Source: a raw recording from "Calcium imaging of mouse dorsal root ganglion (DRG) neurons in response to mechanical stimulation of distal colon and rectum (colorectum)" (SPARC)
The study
The authors remove the mouse colorectum with its spinal nerves and DRGs still attached, keep them in warm Krebs solution, stimulate the colorectum mechanically and then chemically, and map which DRG neurons respond.

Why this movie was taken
It is one of many recordings made across ganglia, animals and stimuli. It shows the L2 DRG of a male mouse, 18.1 weeks, zymosan group. VGLUT2 sensory neurons express GCaMP6f (brighter when calcium rises). The file name suggests graded colorectal distension (15 to 60 mmHg), but this is not certain; onset times are not recorded. Only a small share of a ganglion's neurons serve the colon. Top: widefield fluorescence, reduced in size. Bottom: the same field, aligned, showing each spot's rise over its baseline relative to its surroundings (black none, white 8%), lightly smoothed. The bottom panel hides field-wide changes; movement, focus shifts or debris can light it up, and rings or crescents are probably dust. 175 frames over about 35 s (timing inferred from this mouse's other recordings), one in 12 kept, so brief events can be missed. Scale unknown. The recording was not chosen for its content and may be uneventful.

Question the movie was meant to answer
Do any neurons in this ganglion change their calcium signal during the recording, and if so where and when?

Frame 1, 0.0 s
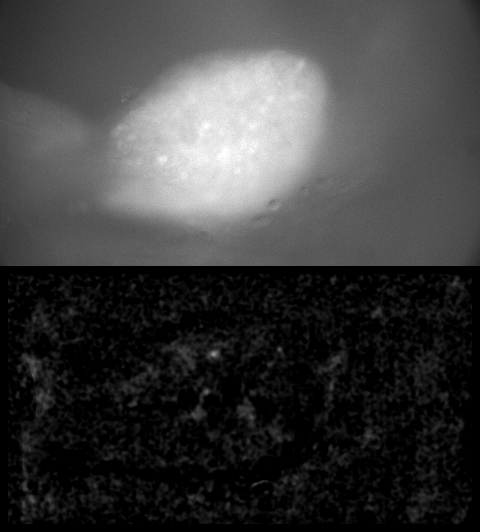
The L2 dorsal root ganglion packs together the cell bodies of sensory neurons, each with one axon that splits toward the periphery and the spinal cord. From other work, colonic afferents at this level travel mainly through the lumbar splanchnic nerves. Stretching the gut wall opens mechanically gated channels in their endings. The resulting spikes can invade the soma, where voltage-gated channels admit calcium and GCaMP6f brightens within a fraction of a second, then fades more slowly as calcium is cleared. Distension, if that is the stimulus here, would therefore appear as a few scattered somata lighting up, with low-threshold afferents recruited before high-threshold ones. Zymosan, an inflammatory yeast-wall extract, can sensitise such afferents, but this one recording cannot test that.

For now the ganglion looks largely quiet. Its many VGLUT2 neurons merge into a diffuse glow, with a few brighter somata that may simply hold more sensor, higher resting calcium or a shallower position. Most of these show no rise over their own baseline. One compact, soma-sized spot in the upper-middle ganglion is modestly raised, with fainter patches nearer the centre. That spot may be a neuron already active or recovering from earlier firing, but one frame cannot separate this from a focus shift.

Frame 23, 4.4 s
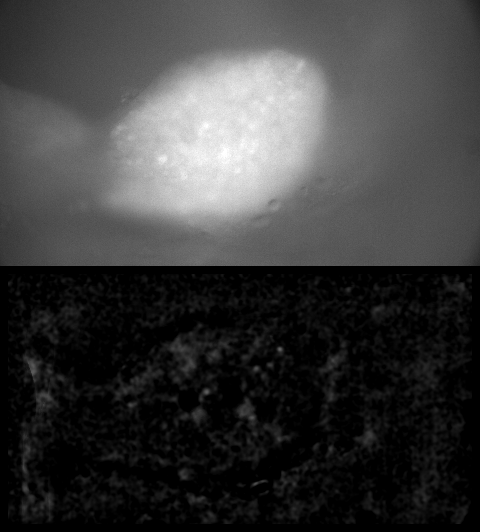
The neuron in the upper-middle ganglion is slowly losing calcium left from activity before the recording began. Its soma-sized signal holds for about the first 2 s, then falls to roughly half by 4.4 s, in the raw fluorescence too. The fainter patches near the centre barely change, so a focus shift across the whole ganglion is a poor explanation. In a similar preparation, GCaMP6f in DRG somata usually returns to baseline within 1 to 2 s of a spike (PMC6513768), so a plateau and slow fall suggest firing that is tapering off rather than one load being cleared. Because the rise was not recorded, its trigger is unknown.

A small upper-right neuron is also active from the start. Its compact signal rises and falls at irregular intervals of about 1 s, strongest near 3.7 s, as isolated spikes would produce. Since the tissue is still, this looks like ongoing firing. Two further spots have appeared, a broad one at the lower margin from about 3 s and a soma-sized one in the upper-central ganglion from about 4 s. Both are weak, probably small calcium rises. Most other neurons stay near baseline.

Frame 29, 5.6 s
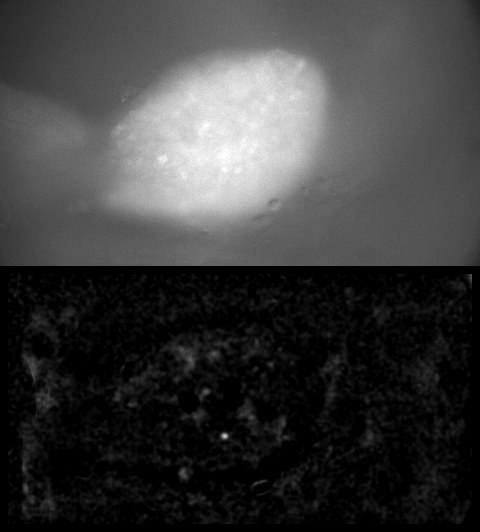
A neuron in the lower-central ganglion begins a clear calcium rise, the strongest onset so far. Its soma is only slightly above baseline at 5.0 s, then brightens in every frame to 5.6 s and now also stands out in the raw fluorescence, where it was indistinct at 4.4 s. Nearby somata stay flat and the tissue is still, which argues against movement or a focus shift. A single spike usually brings GCaMP6f to its peak within about 0.1 s, so a climb lasting some 0.6 s more likely reflects a short train of spikes, each admitting calcium through voltage-gated channels faster than the soma can clear it.

This could be a colonic afferent responding to distension, but with no known stimulus time it could equally be firing spontaneously or serving another tissue. The upper-right neuron falls quiet from about 4.6 to 5.2 s, ending its run of small transients. The lower-margin spot persists, the upper-central one dims but remains, and a right-central spot starts to rise from about 5.4 s. A few scattered neurons may therefore be active together, each on its own schedule, without field-wide recruitment.

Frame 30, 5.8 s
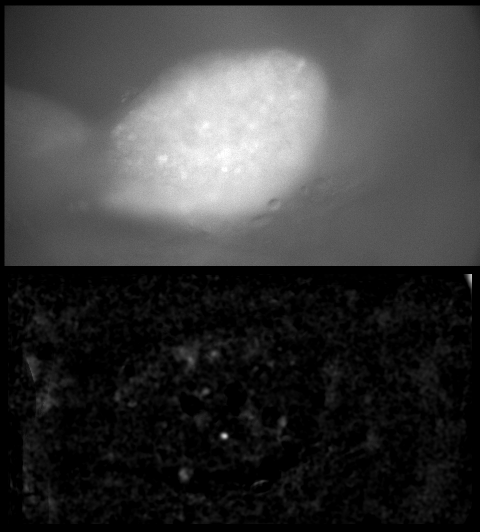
The ganglion has just been displaced as a whole, while the lower-central neuron keeps its calcium high. Aligning this frame needed a clear shift that the previous one did not, so the tissue moved within about 0.2 s. A pull transmitted through the attached nerves as the colorectum is distended could do this, but so could handling or bath flow. The neuron's calcium was already rising before this jump, so the jump itself cannot have caused its onset, although gut pressure could begin to rise before the ganglion is dragged. Its signal stays compact and at least as strong after alignment, as expected if calcium entry still matches or exceeds clearance.

A soma-sized spot in the right-central ganglion is brightening too. Its rise began about 0.4 s before the jump, in the raw fluorescence as well, and overall sharpness does not change as the tissue moves, so a small calcium rise is more likely than a focus effect. The lower-margin spot, present since about 3 s, is also slightly stronger. Both are weak enough that they should be trusted only if they outlast the movement.

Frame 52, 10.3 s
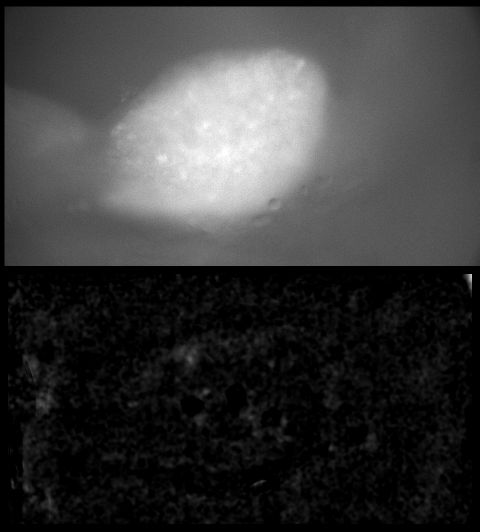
The lower-central neuron stops firing, or nearly so, and clears its calcium. Its soma is still bright at 6.6 s, falls sharply by 7.2 s and is back at baseline by 8.0 s, no longer standing out in the raw fluorescence. The ganglion shifts further until about 8 to 8.5 s, then drifts back almost to its 5.8 s position, yet the soma stays dark, so lost calcium explains the fading better than movement. Recovery within about 2 s suggests a brief spike train whose modest calcium load the membrane pumps and internal stores could remove.

Several weaker neurons are probably active over the same seconds. The right-central soma peaks near 6.8 s and is already fading while displacement still grows, so it does not simply follow position. The upper-central soma, lit before the pull, brightens again near 7 s and most strongly near 8.5 s, as separate small bursts would. The lower-margin spot peaks near 6.3 s and fades by about 9 s; its broad, dim signal suggests a deeper neuron. The upper-middle neuron, half faded earlier, rises slightly again to about 6.4 s. Their timings differ, so this is scattered activity rather than synchronous recruitment.

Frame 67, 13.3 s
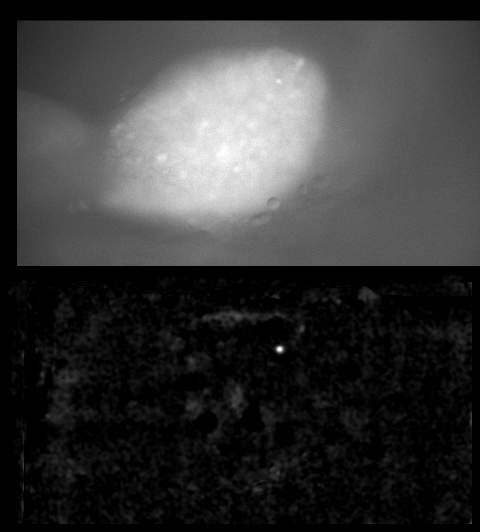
A neuron in the upper-right ganglion fires and loads its soma with calcium, giving the strongest and most compact rise so far. It is the same small soma that flickered during the first 5 s, when nothing was moving, so it can fire without a pull. Its signal is faint at 11.7 s, bright by 12.3 s and still high at 13.3 s, when the soma stands about 15% above its surroundings in the raw fluorescence. A single spike's signal would probably be fading by now, so repeated spiking that keeps calcium entry level with clearance is more likely.

The first pull had let go completely by 10.5 s. The whole ganglion is then pulled again from about 12.5 s, but the neuron was already bright and keeps its place in the tissue, so neither the movement nor dust in the optics explains it. Its small, sharp outline suggests a shallow, small-diameter neuron, a class that includes many C-fibre afferents, though its target is unknown. A second distension step could produce both firing and pull, but that is a guess.

The upper-edge band and shifting central patches appear with the movement and are not responses. The upper-central soma shows one more faint rise near 11 s. The lower-central neuron stays quiet.

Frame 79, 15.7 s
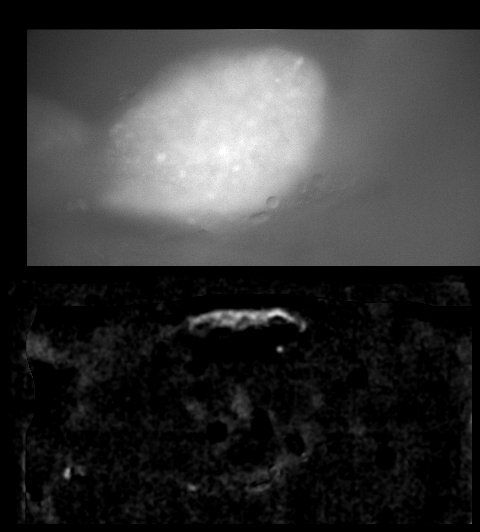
The upper-right neuron clears most of its calcium, then appears to fire again briefly. Its soma stays bright until about 13.9 s and dims through 15.1 s, so calcium removal has overtaken entry. From about 15.3 s it brightens again, modestly but in both the raw fluorescence and the rise over baseline, and it is clearly stronger at 15.7 s than at 15.1 s. One or a few further spikes would do this. The ganglion hardly moves and the bright edge nearby holds steady during the rebound, so neither movement nor the edge explains it.

The ganglion keeps shifting until roughly 14.5 to 14.9 s, then nearly holds its new position, about a fifth of its own length from where it began. If a maintained distension is pulling on the nerves, a signal that falls during the hold and then briefly recurs would suit an adapting afferent still firing sparsely, but that is a guess.

No other neuron clearly joins. The upper-edge band grows with the displacement, the lower-left spot lies outside the ganglion, and the broad central patches persist beside matching dark areas, all better explained by movement than calcium.

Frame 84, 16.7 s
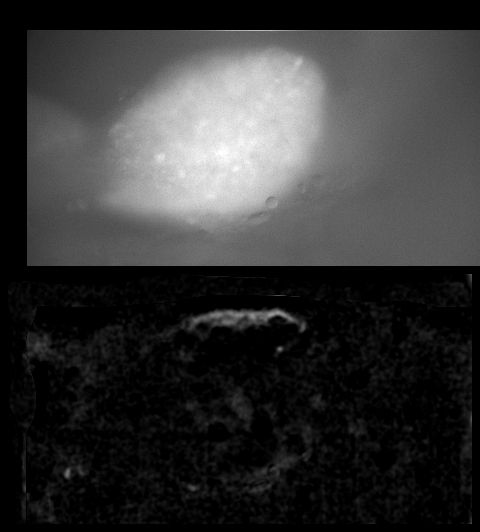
The upper-right neuron's small second rise peaks and begins to clear. Its soma is brightest near 15.9 s, below its earlier maximum, then declines steadily to 16.7 s while the ganglion is held still. A rise of about half a second followed by a fall over the next second is what one or a few spikes would produce in a DRG soma. The neuron therefore probably fires sparsely during this hold instead of merely releasing calcium taken up earlier. Slow release from mitochondria could still support the level beneath this bump, because in other DRG neurons a shoulder on the falling phase is taken as a sign of mitochondrial buffering (PMC3481352), but it would not readily cause the renewed rise.

The further drop at 16.7 s should not be read as faster clearance: the upper-edge band, the central patches and even the spot outside the ganglion weaken in that same frame although the tissue has not moved, so smoothing across neighbouring frames is the likely cause. No other neuron begins a rise, and the lower-central neuron remains quiet.

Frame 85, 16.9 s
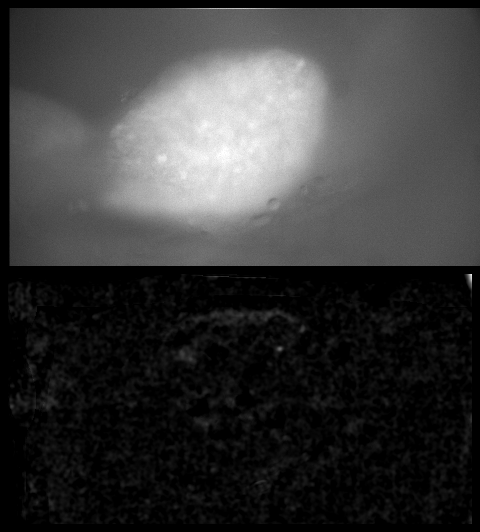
The ganglion recoils most of the way toward its earlier position within about 0.2 s, while the upper-right neuron still holds a little calcium. The shift needed to align the tissue falls sharply, and somata toward the left tip look crisper, so focus has changed too. Such a quick return, after a displacement that took about 2 s to build, would suit release of a pull on the attached nerves, perhaps as the colorectum deflates. Handling or slipping tissue could do the same.

The recoil helps separate calcium from movement. The upper-edge band weakens, and the main central patches and the spot outside the ganglion largely vanish, as movement effects should. The upper-right soma stays compact and in place, which strengthens the case for a slow calcium tail, with no sign of renewed firing.

A faint, broad patch in the upper-left ganglion and a speck at the upper-right edge appear with the recoil, so neither counts as a response yet. No neuron clearly fires at this release.

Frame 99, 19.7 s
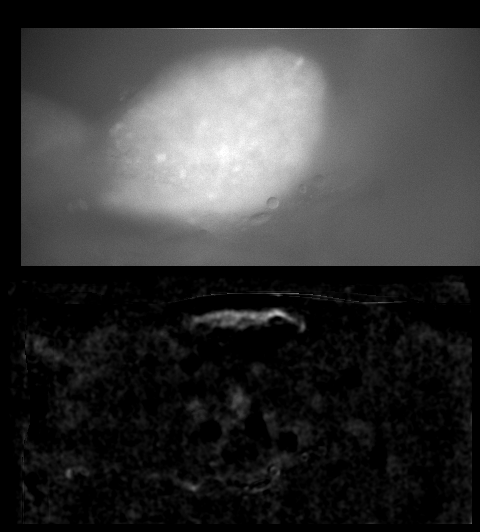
The upper-right neuron finishes clearing its calcium. Its compact signal changes little from 17.1 to about 18.0 s while the ganglion is nearly still, then fades and is almost lost by 18.5 to 18.7 s. Timed from its small second rise near 15.9 s, recovery took about 2.5 to 3 s, somewhat longer than the 1 to 2 s usual for DRG somata in a similar preparation (PMC6513768). A few residual spikes, slow extrusion or mitochondrial release could each stretch it. Most of the fall precedes new movement, so it is a real loss of calcium.

The ganglion then jumps at about 18.7 s and is strongly displaced by 19.3 s, with softer focus. The upper-edge band, the paired light and dark central patches and the spot outside the ganglion all return together, while the upper-left patch seen at rest disappears. These signals follow position rather than calcium, and so probably does the line along the lower margin.

No neuron clearly fires with this pull. The upper-right neuron's silence argues against a simple distension-driven response, although adaptation, or a pull unrelated to the gut, remains possible.

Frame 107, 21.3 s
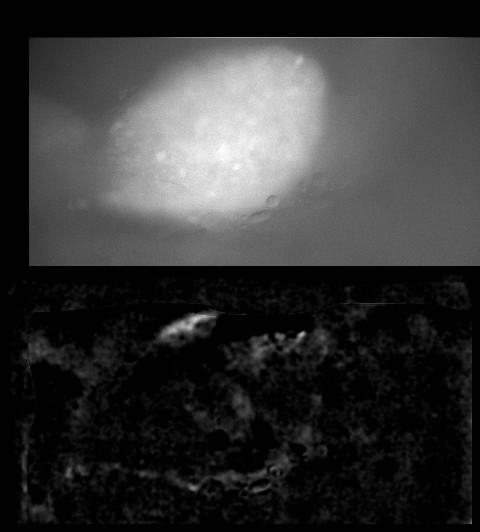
Most of the ganglion's neurons stay quiet while the tissue is held under a pull that is still slowly increasing. The displacement creeps on from 19.7 to 21.3 s, much more slowly than the jump before it. Soft tissue and nerve roots yielding under a steady load could do this, as could a continuing slow pull; neither identifies distension as the cause.

No soma shows the strong, fast rise seen in the lower-central and upper-right neurons. A faint round spot in the upper-central ganglion, clearest at 20.5 to 20.9 s, sits where a soma already lit up before and during the first pull, when part of its signal came while the tissue was still. It could be that neuron firing a few spikes again, but it is weak and is soon lost in brightness around it. The line along the lower margin strengthens as the pull grows, and the central patches keep their dark partners, as movement effects would.

The upper-edge band breaks abruptly at about 21 s, when a speckled patch appears beneath it; the local alignment changes there too, so this is not recruitment. A weak response in the upper ganglion could now be masked.

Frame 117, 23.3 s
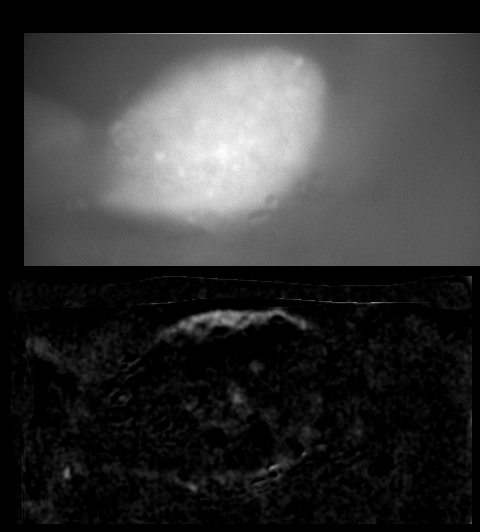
The pull on the ganglion stops increasing and begins to ease, and still no neuron clearly fires. The tissue is nearly steady until about 22.3 s, creeps back through 22.9 s, then moves further toward its rest position by 23.3 s, though it remains displaced. Slow yielding of the tissue alone would not reverse the direction, so the load itself has probably started to drop, whether from the gut, handling or bath flow. As it eases, the speckled upper patch shrinks and the upper-edge band becomes continuous again, confirming that neither was recruitment.

One central spot deserves watching. From about 22.7 s a compact point brightens within the movement-related central patch, and it persists at 23.3 s while the rest of the patch weakens. It could be a neuron admitting a little calcium, but it is faint, and the somata are blurred at 23.3 s, so changing focus or position could also produce it. The fainter spot above it is equally uncertain.

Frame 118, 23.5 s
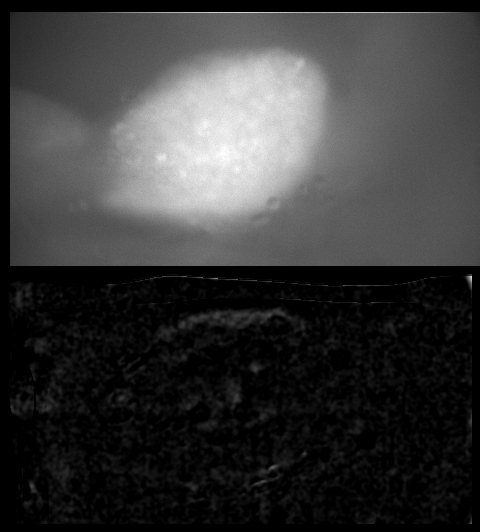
The ganglion springs back most of the way toward rest within about 0.2 s, completing the easing that began near 22.3 s, and no neuron clearly fires at this release. The alignment shift drops sharply and somata regain some sharpness. One left of centre now stands out in the raw fluorescence but shows no matching rise over baseline, so better focus, rather than calcium entry, revealed it.

The central point suspected at 23.3 s dissolves into a dim patch as the upper-edge band, lower-margin line and spot outside the ganglion weaken, so it was probably a movement effect. The upper-central spot stays compact while these fade, which favours a small calcium rise.

The pulls are now regular: they began near 5.8, 12.5 and 18.7 s, with final returns near 10.5, 16.9 and 23.5 s, and each reached further than the last. Holds of nearly 5 s with short gaps match the 5 s steps of increasing pressure used in a published version of this preparation (PMC6513768), and a fluid-flow recording of this ganglion shows no such pulls. Distension is therefore the likely cause. No neuron responds at every step, so none yet behaves like an afferent driven by each distension.

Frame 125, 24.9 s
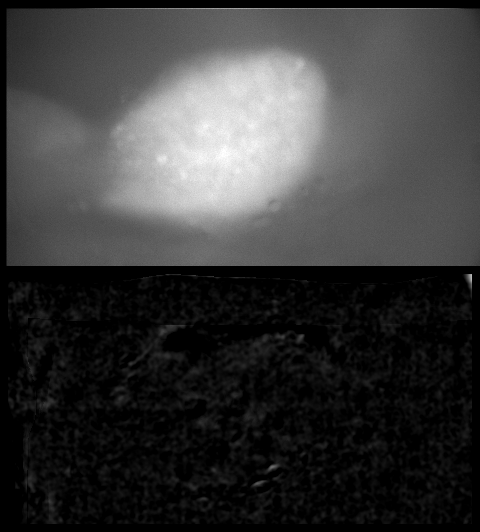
A neuron in the upper-central ganglion probably clears a small calcium load. The faint compact spot still visible at 23.5 s outlasts the recoil, is soma-sized at 23.9 s, weakens by 24.1 s and is almost lost by 24.9 s. The ganglion is nearly still from 23.7 to 24.7 s and its central patches barely change, so a local calcium fall explains this better than movement. The same soma brightened before and during the first pull and again faintly around 20.5 to 20.9 s, so it is probably a neuron that fires small bursts from time to time. Such a weak signal would suit a few spikes, or a deeper soma blurred by overlying tissue. Part of the present rise developed while the tissue was moving, so it remains probable rather than proven.

No other neuron fires during this rest, and the lower-central and upper-right neurons stay dark. At 24.9 s dark bands under the upper edge and the lower-margin lines return faintly, although the tissue itself has not yet moved. Smoothing across neighbouring frames can produce this, so it marks neither recruitment nor a calcium change.

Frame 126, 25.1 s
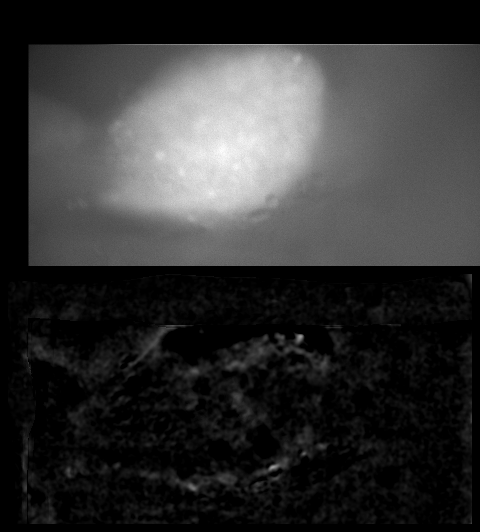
The ganglion is pulled for a fourth time, with no convincing neuronal firing at its onset. The tissue is at rest at 24.9 s and far displaced by 25.1 s, so this pull, like the third, arrives almost in one step. Pulls now begin near 5.8, 12.5, 18.7 and 25.1 s, about 6.2 to 6.7 s apart. Four successive distension steps would suit this timetable, because a published version of this preparation uses four 5 s steps (PMC6513768). Gut contractions are less likely to keep such regular time.

The tissue also seems to tilt: a soma in the lower-central ganglion and the lower margin sharpen while upper and left somata soften. That lower soma newly stands out in the raw fluorescence but has no matching compact rise over baseline, so focus explains it better than calcium entry. The upper-right point sits on an edge structure, and the marginal lines and central patches return as in earlier pulls. A weak calcium rise could be masked here, but nothing suggests recruitment.

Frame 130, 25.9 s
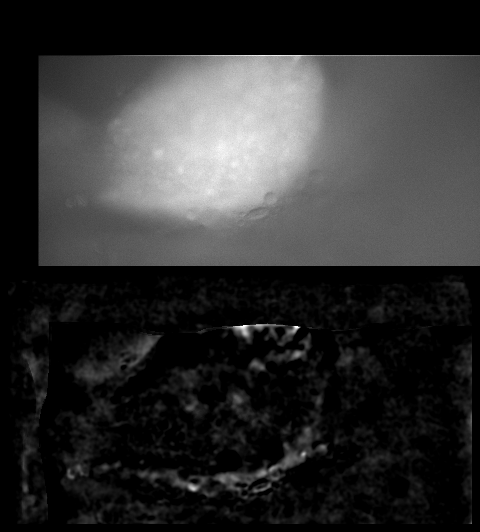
The ganglion is drawn steadily further through this fourth pull, and still no neuron convincingly fires. After the fast jump at 25.1 s, the displacement grows in small, fairly even steps to 25.9 s. Soft tissue and nerve roots stretching under a maintained load would creep like this, but so would a load that is still rising.

The lower-central soma that sharpened at 25.1 s fades into the general glow as the pull deepens, supporting focus rather than calcium entry. The upper margin of the ganglion is now leaving the recorded field, and the bright edge band and speckles appear there abruptly at 25.7 s, so they are not recruitment. Any neuron at that margin is temporarily unobservable.

A compact spot just below this margin emerges at 25.7 to 25.9 s. It could be a small calcium rise, but it appears with the edge changes and has no distinct soma in the raw fluorescence. Two central patches strengthen gradually with the displacement, as in earlier pulls.

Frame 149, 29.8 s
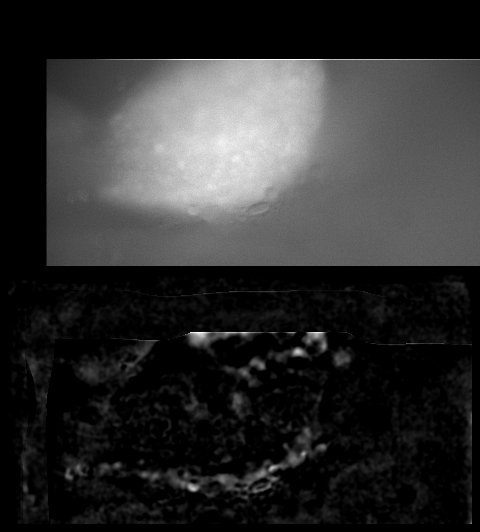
The ganglion reaches the limit of its fourth pull and is held there, and its visible neurons stay quiet under the load. The displacement grows more slowly through 27.2 s, peaks near 27.8 s and eases only slightly by 29.8 s. The last two returns came about 6.6 s apart, so another is due soon; this small easing may be its beginning.

The compact spot flagged at 25.9 s now looks like a movement effect rather than a small calcium rise. By 26.6 s it has become part of a branched chain under the upper margin, which appears together with a patch just outside the ganglion and then keeps nearly the same shape for over 3 s. Separate neurons would be expected to load and clear calcium on their own schedules. The two central patches also hold, at low contrast.

If this is distension, the sustained phase recruits no visible afferent, though the upper margin remains out of view and weak responses beside it could be masked.

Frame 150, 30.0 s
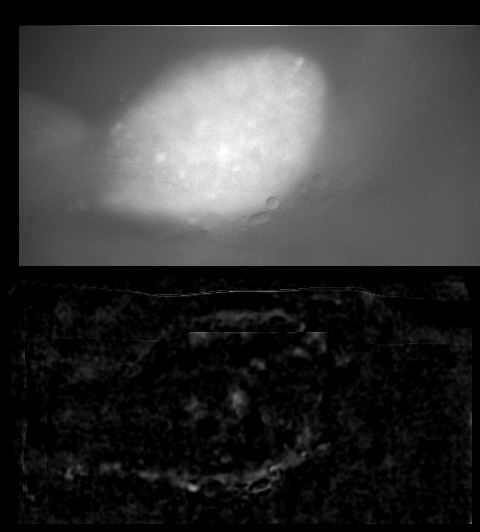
The ganglion recoils again within about 0.2 s, with much of its upper margin returning to view, and no neuron convincingly fires at this release. Returns now fall near 10.5, 16.9, 23.5 and 30.0 s, about 6.5 s apart, each ending a pull held for some 4 to 5 s. Such regular, abrupt releases suit pressure steps being switched off in the colorectum better than gut contractions, although no pressure record confirms it. The slight easing before 29.8 s probably led into this faster release.

The branched chain under the upper margin breaks up and fades at once, faster than several somata would be expected to clear calcium together, which supports reading it as movement. The soma left of centre sharpens without a matching rise over baseline, as it did at 23.5 s, so focus explains it. The elongated bright body at the upper-right edge lies on the returning margin, where a speck also appeared after an earlier recoil.

One central patch persists and looks slightly stronger while the marginal signals weaken. It could be a deep neuron admitting calcium, but only if it outlasts the remaining displacement.

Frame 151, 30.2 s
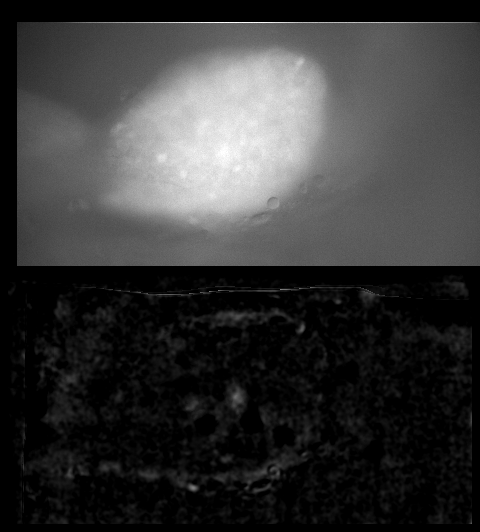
The ganglion finishes most of its recoil, settling a little further toward rest after the fast release, and no neuron fires as the load comes off. The remaining displacement shrinks only slightly from 30.0 to 30.2 s, as expected when stretched nerve roots and connective tissue relax after an abrupt unloading.

The patches under the upper margin and the two spots below them vanish within this single step. Calcium in a sensory soma would rarely clear in several places at once that fast, so these were probably movement effects at the returning edge. The bright body at the upper-right edge also shrinks to a small crescent, which fits an edge structure better than a neuron.

The central patch holds about the same strength, but the dark areas beside it are now more distinct. That pairing favours a residual position or focus difference over calcium entry, although a deep, slowly clearing neuron is not excluded while some displacement remains.

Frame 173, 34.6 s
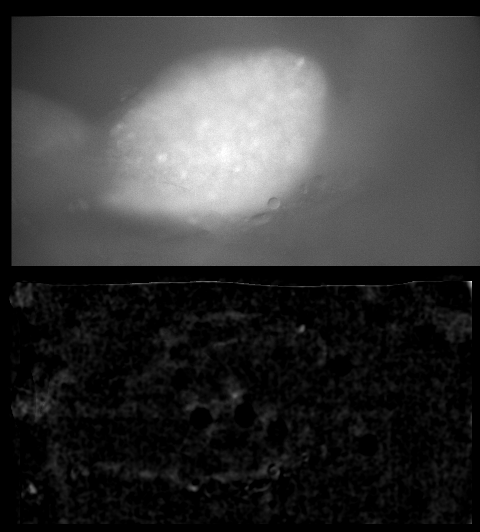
A central neuron probably makes a small calcium rise while the ganglion slowly relaxes. Within the patch flagged at 30.0 s, a soma-sized point sharpens from about 31 s, is strongest near 32.2 to 32.6 s and then fades, leaving only a faint point by 34.6 s. The raw fluorescence rises and falls at the same place, by about 2% over its surroundings. The tissue only creeps toward rest meanwhile, so a reversing signal fits calcium entry and clearance better than drift. The lingering patch and its dark neighbours keep it short of proven; a few spikes in a deeper cell would suffice.

A fifth pull, due near 31.5 s if the series were continuous, does not come. Four pulls, the last reaching furthest, suit a finite series of graded distensions better than a running pump, though gut contractions could pause too.

Overall, the lower-central and upper-right neurons give the clearest responses, with several weaker candidates clustered around the first pull. Both clear rises began slightly before the tissue moved, so early pressure could have contributed. Yet the upper-right neuron also fired before any pull, and neither responded to the later, larger ones, so neither behaves like a simple pressure-graded colonic afferent.

